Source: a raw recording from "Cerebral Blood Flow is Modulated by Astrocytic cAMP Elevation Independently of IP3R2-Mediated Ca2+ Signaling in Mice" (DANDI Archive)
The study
The authors ask whether raising cAMP in mouse cortical astrocytes changes vessel diameter, and whether this needs calcium release through IP3R2. bPAC, a bacterial enzyme that makes cAMP under blue light, is expressed in astrocytes by AAV. Controls, IP3R2 knockouts, startle and whisker stimulation are comparisons.

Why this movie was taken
One of several bPAC recordings; it was not selected and may be uneventful. Awake female, 12 weeks; the file lists an Itpr2 mutant strain, but the caption does not say whether she is a knockout. One-photon macroscope view of somatosensory cortex from above. Albumin-mScarlet labels plasma. Left: fluorescence. Right: smoothed change from the first 14 s, -5% black to +5% white, mid-grey none. Bright lines on both walls mean widening, dark lines narrowing, one of each movement. Blue light: 14.2-15.2 s; its leak can dim all vessels during the pulse. Clip 0-89.4 s, 150 frames, about 0.6 s apart (three raw frames averaged), from raw frames 255-704 of 1600. Sideways shifts were corrected and broad brightness changes divided out; slow, even vessel brightening can reflect background bleaching. Scale unknown; view may be rotated or mirrored.

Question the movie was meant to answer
Does surface vessel diameter change after the blue-light pulse, and if so, when, where and in which direction?

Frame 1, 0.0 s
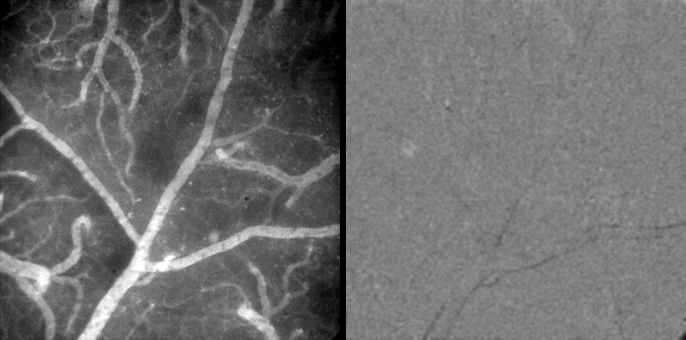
The surface vessels of an awake mouse's somatosensory cortex are carrying blood, outlined by albumin-mScarlet in the plasma. Long, smooth trunks of even calibre meet in a Y, with a lower trunk, an upper trunk, a left branch and a side branch. Narrower branching vessels lie between them, several ending abruptly, probably where they dive into or emerge from the cortex. The Y could be an artery dividing or a vein collecting; the plasma label alone cannot say which.

Arterial smooth muscle sets vessel diameter by contracting or relaxing, and so controls inflow. Veins have little muscle and change calibre more passively, with pressure and volume. Astrocytes, unlabelled here, wrap vessels inside the cortex with endfeet and form the surface layer beneath the pial vessels. They can release vasoactive signals, often linked to calcium. Blue light will make bPAC produce cAMP in these astrocytes, testing whether that signal reaches the vessel wall. Because her Itpr2 status is unclear, this animal alone cannot settle whether IP3R2 is needed.

The network is at rest, 14 s before the pulse. The trunks are about 1-2% narrower than their baseline average, within the range of the spontaneous fluctuation expected in awake vessels, which sets the background for judging any response.

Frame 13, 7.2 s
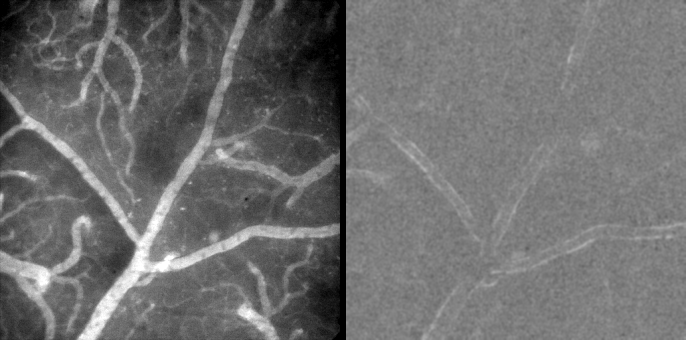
The Y-shaped trunks relax to about 4% above their average width, seven seconds before any blue light, so bPAC cannot be the cause. They first narrow by about 3% at 5.4 s, then widen at 6.6 s and hold at 7.2 s. The left branch, upper trunk and side branch move together, while the wider lower trunk changes only about half as much.

The branching vessels between them, including the tortuous vessel on the left and the tree near the upper trunk, keep their calibre within about 1%. A pressure rise, a brain movement or a focus shift should mark neighbours too, so this selectivity points to active muscle in the trunks, which are therefore probably arteries. In awake mice, spontaneous oscillation at 0.05-0.25 Hz is strongest in arterial walls and weakest in veins [PMC12361817]. The plasma label does not prove the identity.

Smooth muscle loosening and tightening its tone would produce this swing. It sets a practical standard: a response to the pulse must exceed or outlast a change of this size.

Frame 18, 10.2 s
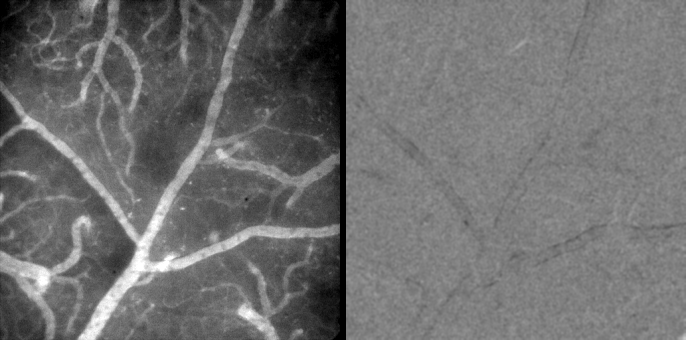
The probably arterial trunks are still cycling around resting tone, with four seconds left before any blue light. The widening at 7.2 s fell to about 1% within 0.6 s, rose weakly to about 2% at 9.0 s, and has now reversed into about 2% narrowing. The left branch, upper trunk and side branch change together and the lower trunk least, while the other branching vessels hold their calibre.

The earlier widening is therefore one phase of an oscillation rather than a sustained dilation. Reversals every few seconds lie inside the vasomotion range reported for awake mouse arteries, where activity spans roughly 4-20 s cycles [PMC12361817], so a contracting and relaxing muscle wall can explain them without a change in venous pressure. Muscle along connected branches could share this rhythm by passing electrical signals from cell to cell or by responding to a common nervous drive; neither is visible here.

After the pulse, only a change larger or longer than these swings will stand out.

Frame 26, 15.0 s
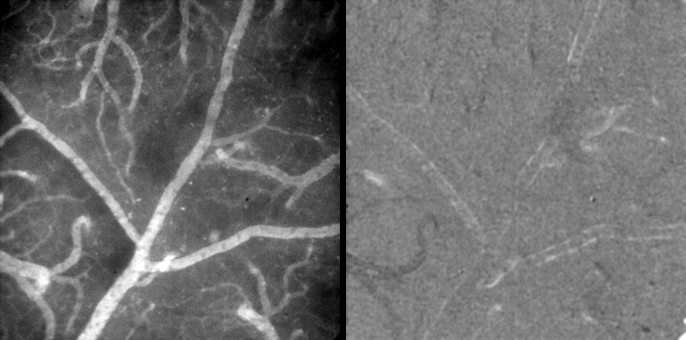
The probably arterial trunks begin to widen as the blue light ends, less than a second and a half after its onset. Beforehand they drifted only between about 2% narrow and 1% wide. At 14.4 s, just after onset, every vessel dimmed along its whole width, as expected from light leak rather than constriction, and trunk width barely changed. By 15.0 s the left branch, upper trunk and side branch are about 3-5% wider, with bright lines along their walls.

This is so far no larger than the spontaneous widening at 7.2 s, but it starts within the pulse. Awake pial arteries can respond this quickly: after a brief whisker stimulus they reach peak dilation in 1.3-2 s [PMC7481125]. Startle, light acting directly on smooth muscle and astrocyte cAMP therefore all remain possible.

Short vessels beside the upper trunk and a blunt-ended vessel at the far left brighten too, while the tortuous vessel on the left stays dark from the leak without changing calibre. What the trunks do after 15.2 s will separate a response from another swing.

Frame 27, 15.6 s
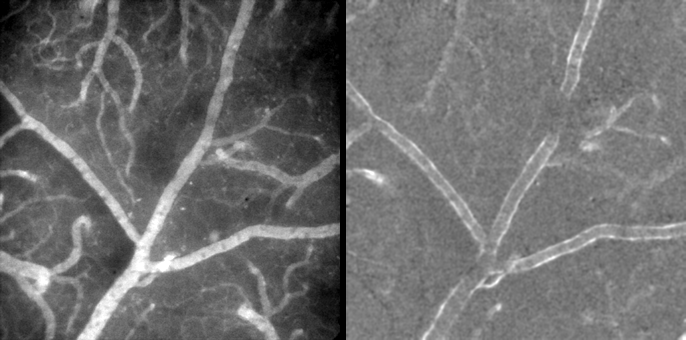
The probably arterial trunks are now clearly dilated, about 1.4 s after light onset. Their branches are 10-16% wider than baseline and the broader lower trunk about 5%, two to three times the largest earlier swing. Bright lines run along both walls, and the lumens brighten by only a few per cent. The thin vessels feeding from the upper trunk and left branch widen as well, and the blunt-ended vessel at the far left, perhaps a diving arteriole, by about 14%.

The tortuous vessel on the left, the tree near the upper trunk and the broad branching vessel beside it brighten at most faintly and do not widen. A venous pressure rise, brain movement or focus shift would not spare them so selectively, so smooth muscle relaxing in one arterial tree fits best.

The trigger is open. Startle can dilate arteries through neural activity. Blue light alone relaxes arteriolar muscle in mice without any opsin, leaving veins unchanged [PMC5290324]. Astrocyte cAMP is not excluded by timing, since light-driven astrocytes carrying a different opsin raised blood flow with an average onset of 0.7 s [PMC4468581]. One stretch of the upper trunk lacks clear wall lines, where the image is locally uneven.

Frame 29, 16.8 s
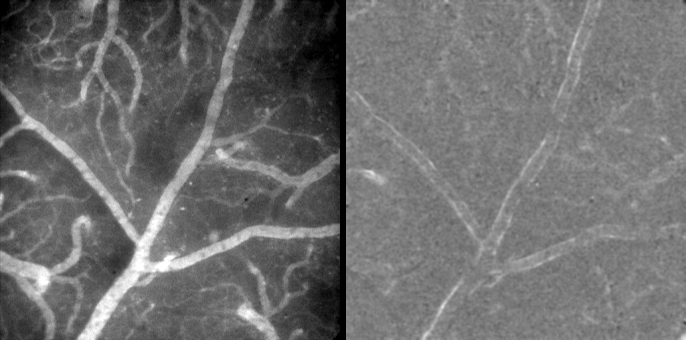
The probably arterial trunks are regaining tone, within about two seconds of first dilating. They were still about 10% wide at 16.2 s and have fallen to about 5% by 16.8 s, with the outer side branch leading at under 3% and the outer upper trunk slowest at about 8%. The blunt-ended vessel at the far left is still about 9% wide, and the short vessels beside the upper trunk have faded. The vessels that did not widen still show no change in calibre.

A brief relaxation followed by muscle recontracting would explain this rise and fall, and resembles the short dilation that follows a brief sensory stimulus in awake mice. A startle at the light or direct photodilation remains a likely trigger, though behaviour is not shown. Astrocyte cAMP would probably outlast so short a pulse, so a slower bPAC effect could still follow.

The stretch of upper trunk without clear lines at 15.6 s widened too, by about 6% at 16.2 s, so its wall is not rigid.

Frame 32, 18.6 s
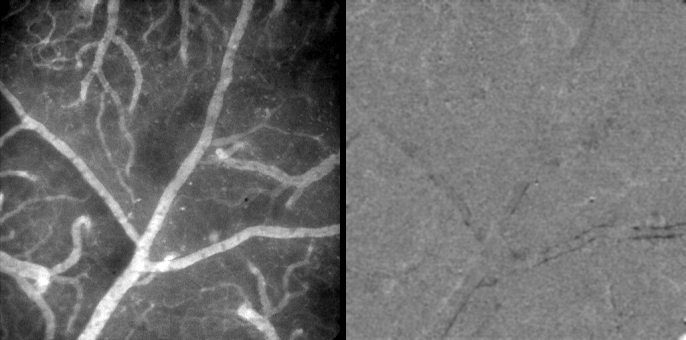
The probably arterial trunks have closed past their resting calibre, about 4.4 s after light onset. Their dilation fell to about 4% at 17.4 s and 2% at 18.0 s, when the side branch had already reached baseline. By 18.6 s the side branch is about 4% narrower than baseline, with paired dark lines along its outer part, while the left branch, upper trunk and lower trunk are about 1% narrow.

The blunt-ended vessel at the far left trails: it is still about 8% wide at 18.0 s and 3% at 18.6 s. Different parts of the tree thus regain tone at different moments, which suits muscle contracting locally better than a single fall in pressure.

An overshoot of tone after a dilation could reflect smooth muscle recontracting strongly once its calcium recovers, or a vasoconstrictor signal released after arousal; neither is visible. At 2% on average this narrowing is still within the spontaneous range, so it is not yet a response. No sustained dilation that would point to astrocyte cAMP is visible so far.

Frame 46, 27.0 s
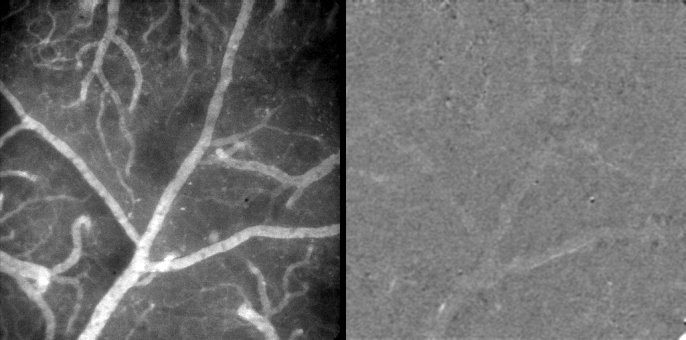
The probably arterial trunks constrict below resting calibre and then recover, making the undershoot a real second phase. They are about 6% narrow by 19.2 s and reach about 7% at 19.8-20.4 s, roughly six seconds after light onset, with paired dark lines along the left branch, upper trunk and side branch. The lower trunk narrows by about 4%, and the blunt-ended vessel at the far left by 3-4%. The narrowing stays near 4% through 22.8 s and has almost gone by 24.0 s.

It is twice as deep as the baseline troughs and lasts about five seconds, so ordinary vasomotion does not explain it. The vessels that did not dilate also keep their calibre now, which points to arterial muscle contracting rather than to a general fall in pressure. Rebound after the dilation, sympathetic or other constrictor drive after a startle, and a delayed effect of astrocyte cAMP are all possible; nothing here separates them.

By 27.0 s the trunks are within about 1% of baseline, so no renewed dilation is established.

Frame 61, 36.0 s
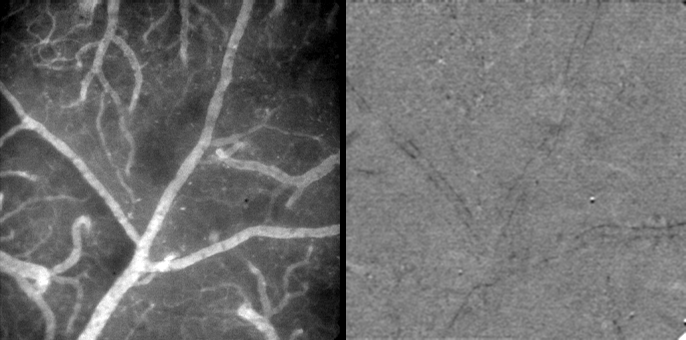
The probably arterial trunks return to spontaneous cycling around resting tone, ending slightly constricted at 36.0 s, almost 21 s after the pulse ended. They narrow by about 3% at 28.2 s, widen by 1-2% at 30.6 s, narrow by about 2% at 33.6-34.2 s, and after a brief recovery are about 3% narrow at 36.0 s. The left branch shows this last narrowing best, at about 5%, with paired dark lines, and the lower trunk least. The faint brightening at 27.0 s did not grow into a second dilation.

The size and pace of these reversals match the swings before the pulse, so vasomotion is enough to explain them. The blunt-ended vessel at the far left narrows with the trunks, by about 3%, as a branch of the same arterial tree might. The vessels outside that tree do not follow.

A delayed astrocyte cAMP effect would be expected to shift the average calibre for longer. The trunks instead swing around baseline, leaning only slightly narrow, so none is evident.

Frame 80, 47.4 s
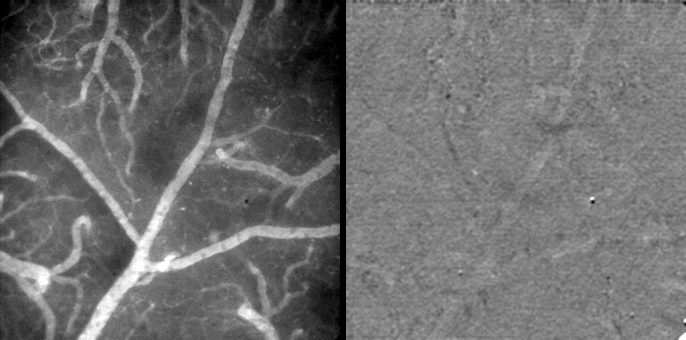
The probably arterial trunks do not hold the narrowing seen at 36.0 s, which argues against a sustained, delayed cAMP effect on them. They are 1-2% wide at 37.2 s, narrow again by 3-4% at 39.6-40.8 s, reach baseline by 42.6 s and then stay within about 1% of it to 47.4 s. Slow vasomotion explains such reversals, and the last few seconds are one of its quieter spells.

A slender vessel between the left branch and upper trunk behaves differently. From 42.0 s it carries a dark line, still present at 47.4 s, that darkens the middle of the vessel with a faintly bright border on one side. Its width does not fall; if anything the vessel looks a few per cent broader and displaced by a fraction of its width. A slight change in depth or position fits that better than constriction. The line also appears abruptly, about 28 s after the pulse, while the arterial trunks are steady, so nothing ties it to astrocyte cAMP.

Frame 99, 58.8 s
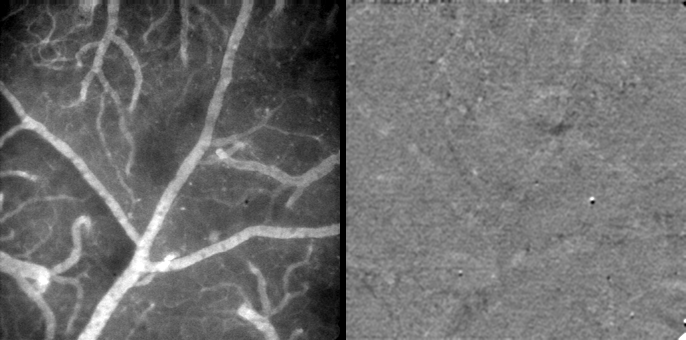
The probably arterial trunks keep cycling around resting tone and are close to it at 58.8 s, about 44 s after the pulse, with no sustained dilation or constriction. They narrow by 2-3% at 49.8 s, widen slightly to about 1% at 51.0 s, narrow by about 3% at 52.2-52.8 s and again at 55.8-56.4 s, and return by 58.8 s. The left branch and side branch show the narrowings best. These are arterial vasomotion of the same size as before the pulse, though the average now sits about 1% below baseline.

The vessels outside this tree keep their calibre throughout, so a shared pressure change is not needed to explain the trunks.

The slender vessel between the left branch and upper trunk stays dark through these swings, most clearly around 51.0 s. It is still no narrower than at the start, so a slow constriction is not supported; a small lasting change in its depth or position remains the better reading. Its course gives no link to astrocyte cAMP.

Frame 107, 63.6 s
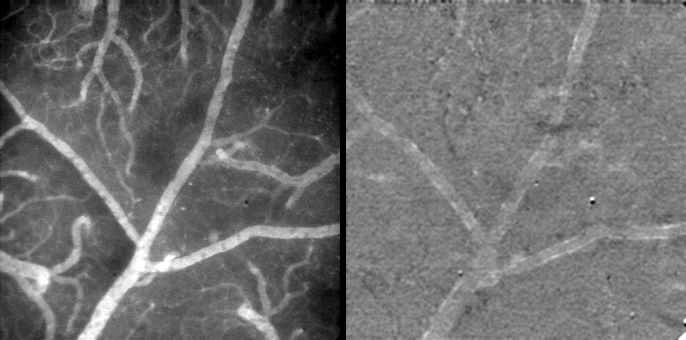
The probably arterial trunks dilate again at 63.6 s, about 48 s after the pulse ended. They are about 2% wide at 60.6 s, narrow by about 2% at 61.8 s, then widen from 63.0 s to about 5% by 63.6 s. The outer upper trunk and side branch gain most, at 5-7%, and the lower trunk only about 2%. The lumens brighten by 2-4%, in part because a deeper column of plasma fills a wider vessel.

The change is too quick for background bleaching. The tortuous vessel on the left and the tree near the upper trunk do not widen with it, so muscle relaxing in the arterial tree fits better than a focus shift or a shared rise in pressure. It is only slightly larger than the swing before the pulse, so it may be a strong cycle of vasomotion or a small response to behaviour, which is not shown. Either way, arteries here can relax this much without new light.

The slender vessel stays dark while the trunks dilate, as it has since 42.0 s.

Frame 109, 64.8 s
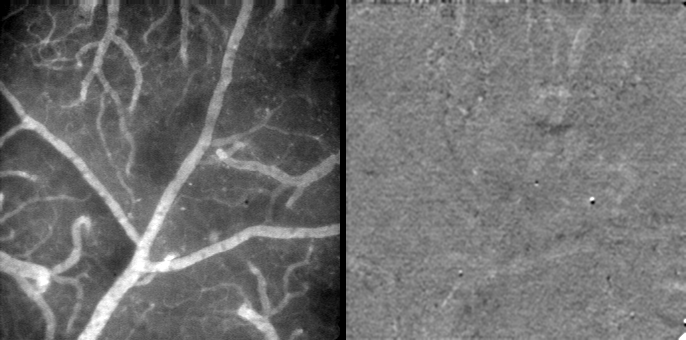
The probably arterial trunks lose their dilation almost at once, about 50 s after the pulse. They are still about 5% wide at 64.2 s and within 1% of baseline by 64.8 s, apart from the outer upper trunk at about 3%. The whole event lasts about two seconds.

A fall of 4% in 0.6 s matches the steepest reversals seen before the pulse, so arterial muscle can produce it; a brain shift is not needed, and vessels outside the tree keep their calibre. It is too brief to be the relaxation expected from lasting cAMP. The dilation after the pulse was more than twice as large, took several seconds to fade and was followed by clear constriction, which has not appeared here so far.

The slender vessel's dark line remains faintly traceable, with no matching change in its width.

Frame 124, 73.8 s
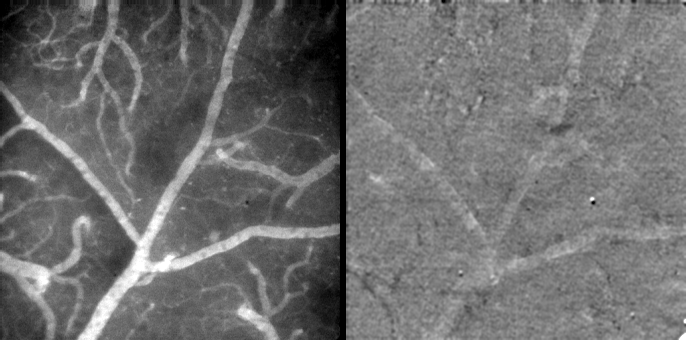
The probably arterial trunks run through several constrictions and then begin to relax, ending about 59 s after the pulse. They narrow by about 4% at 66.0-66.6 s, recover to within 1% at 67.8 s, narrow by about 3% at 68.4 s and again at 70.8 s, and stay about 3% narrow at 72.0-72.6 s. Paired dark lines mark the left branch and the lower half of the upper trunk. A narrowing thus follows the short dilation, but it is hardly deeper than ordinary vasomotor troughs and is shallower than the 7% after the pulse.

By 73.8 s the trunks have swung to about 2% wide and their lumens brighten by 1-4%, too fast for bleaching, so smooth muscle has started to relax. The blunt-ended vessel at the far left narrows at 66.0 s and brightens now, following the same tree. Vessels outside it keep their calibre.

The slender vessel stays dark through 73.2 s and begins to fade only as the trunks widen. None of these reversals resembles sustained cAMP-driven relaxation.

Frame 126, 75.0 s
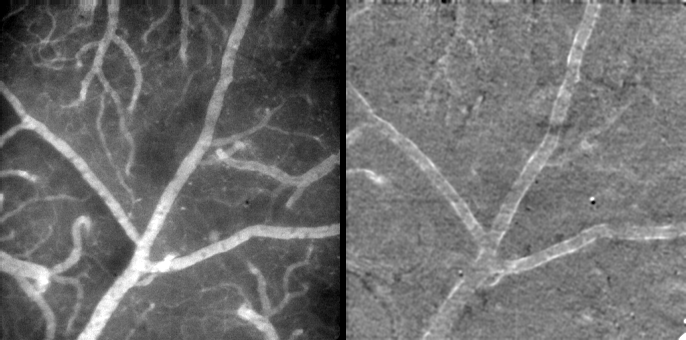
The probably arterial trunks dilate strongly about 60 s after the pulse ended, with no new light to drive it. From about 2% at 73.8 s they widen to 7% at 74.4 s and 9% at 75.0 s. The branches gain 7-12% and the lower trunk about 3-4%, the same grading as after the pulse, and bright paired lines mark the walls.

The blunt-ended vessel at the far left widens by about 11% and the thin vessel joining the upper trunk brightens too. The tortuous vessel on the left, the broad vessel beside it and the tree near the upper trunk do not widen. One arterial tree is therefore relaxing again while neighbouring vessels, probably veins, keep their calibre. Running drives rapid dilation of pial arterioles in awake mice [PMC7556878], so movement or arousal is a likely trigger, though behaviour is not shown.

This dilation approaches the 12% reached at 15.6 s, so size alone cannot tie the earlier event to astrocyte cAMP. The slender vessel is no longer clearly dark.

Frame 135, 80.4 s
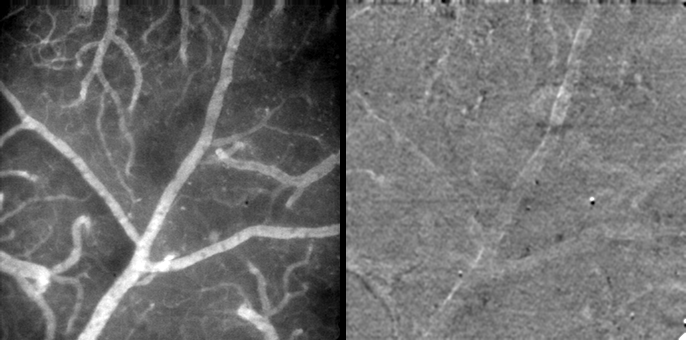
The probably arterial trunks hold their dilation for several seconds and then regain tone, ending about 65 s after the pulse. Their width stays 7-11% above baseline from 75.6 to 79.8 s, with a shallow dip shared by all branches at 76.8 s and a peak of about 11% at 79.2 s. By 80.4 s it has fallen to about 3%, most visible in the outer upper trunk. No undershoot is visible yet.

At about six seconds this dilation lasts roughly three times as long as the one after the pulse, and is nearly as large. Neither size nor duration therefore marks the earlier event as cAMP-driven. A plateau with a fast end suits a period of continued drive to the arterial muscle, such as a bout of running or arousal, which then stops; that is a guess.

The branching vessel at the lower left carries dark streaks, but these follow one wall. Its width has changed by no more than about 2%, and the tissue there has shifted very slightly, so displacement explains them better than constriction.

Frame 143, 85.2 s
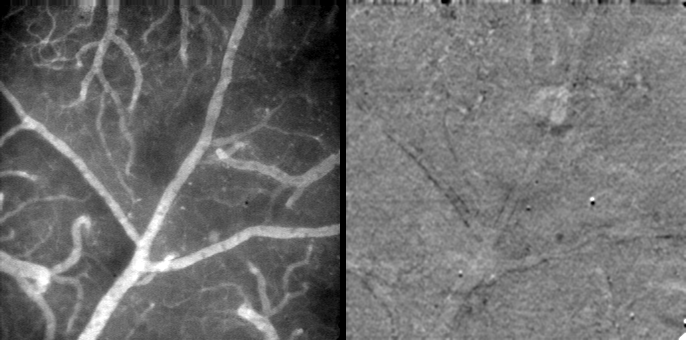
The probably arterial trunks return to spontaneous cycling after their long dilation, ending about 3% narrow at 85.2 s. They narrow by about 3% at 81.6 s, recover to baseline by 84.0 s, then narrow again by 85.2 s, when paired dark lines border the left branch, about 6% below baseline, and the lower upper trunk. The side and lower trunks change less.

These troughs are no deeper than those before the pulse, so this long dilation is not followed by a clear undershoot. That contrasts with the shorter dilation after the pulse, which gave way to about 7% narrowing lasting roughly five seconds. The difference could mean that startle or light adds a constrictor phase that a spontaneous dilation lacks, but one example of each cannot show it.

The slender vessel's dark line returns from about 82.2 s. The bright patch on the outer upper trunk spills into neighbouring tissue and persists after the vessel has closed, so it probably reflects local brightness drift rather than residual dilation.

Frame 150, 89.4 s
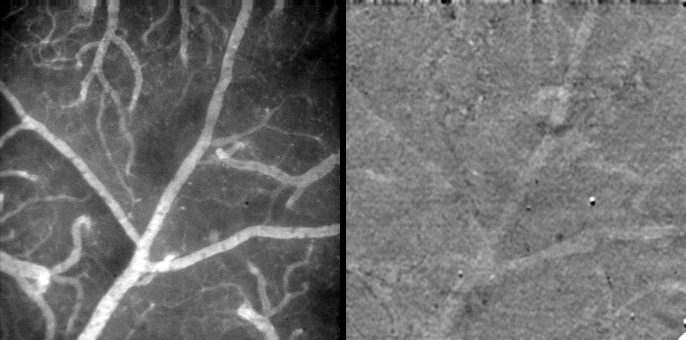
The probably arterial trunks end the clip close to resting calibre, about 74 s after the pulse. The narrowing at 85.2 s eases to under 1% by 85.8 s, with a lasting trace in the left branch, which stays 2-3% narrow to 88.8 s. The side branch meanwhile is 2-3% wide from 88.2 s, so the branches are drifting slightly apart rather than dilating together. The blunt-ended vessel at the far left is about 4% wide at the end.

The lumens of the side branch and upper trunk brighten by a few per cent without clear paired wall lines; bleaching of the background probably contributes. The slender vessel's dark line is still present in the last frames, so that change is lasting and does not simply follow arterial tone.

One arterial tree dilated just after the pulse, then constricted, and later dilated nearly as much without light. No sustained cAMP-linked change is visible, though the pulse may have triggered the first dilation through startle, direct photodilation or cAMP. One animal of unclear genotype cannot settle the role of IP3R2.

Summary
Blood plasma outlines the surface vessels of awake somatosensory cortex. One connected tree of wide trunks, with its thin side vessels, repeatedly changes calibre while neighbouring vessels hold theirs. Fast, selective and largely synchronous changes point to smooth muscle, so this tree is probably arterial and several unchanging vessels are probably veins; the plasma label cannot prove it. Astrocytes, cAMP and calcium are not visible.

Before the pulse the tree cycled by 3-4%, as in arterial vasomotion, which in awake mice is strongest in arterial walls and weakest in veins [PMC12361817]. After light onset at 14.2 s it was about 4% wider at 15.0 s, peaked at about 12% at 15.6 s, and passed baseline by 18.6 s. It then constricted, to about 7% at 20.4 s, and recovered by 24.0 s.

Without new light, small swings continued. A 5% dilation came at 63.6-64.2 s, and one of 7-11% lasted about six seconds from 74.4 s. The clip ended near resting calibre.

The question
Partly. Diameter does change after the pulse: the probably arterial trunks widen at 15.0-18.0 s, by 10-16% in the branches and 5% in the broad lower trunk, then narrow at 18.6-23.4 s. Thin connected vessels and a blunt-ended vessel at the far left also widen. The tortuous vessel on the left, the tree near the upper trunk and other neighbours do not change clearly.

The cause is not answered. The timing suits a startle, since awake pial arteries peak 1.3-2 s after a brief whisker stimulus [PMC7481125]. It also suits direct photodilation, which relaxes arterioles but not veins in mice without opsins [PMC5290324], and does not exclude astrocyte cAMP. In another recording of this mouse one vessel widened by 6-7% in the same frames while a vessel crossing it did not. One control recording showed no clear change, but recordings from other bPAC mice were mixed. The later dilation without light was nearly as large and lasted longer. No sustained change follows. With one trial and unclear genotype, the movie cannot test cAMP's effect or the need for IP3R2.

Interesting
1. The same arterial tree dilated by 7-11% from 74.4 s without light, for about six seconds. Running or arousal could drive it. I am confident of the dilation and unsure of the trigger; recording running, pupil size and breathing alongside diameter would test it.

2. The constriction after the pulse, about 7% and roughly five seconds, was the only narrowing clearly beyond spontaneous swings; the longer dilation at 74.4 s was followed by no more than an ordinary trough. It might be rebound, a constrictor signal after startle, or a delayed effect of cAMP. Confidence that it differs is moderate, with one example of each. Repeated pulses in bPAC and opsin-free mice, with light hidden from the eyes, would separate these.

3. The branches widened by 10-16% but the broad lower trunk by only about 5%, in both large dilations. Downstream arteries may relax more than the parent, or conducted dilation may weaken along it. Confidence in the grading is moderate, because blur can reduce the apparent change in a deep or wide vessel; two-photon line scans with a smooth-muscle calcium reporter would decide.

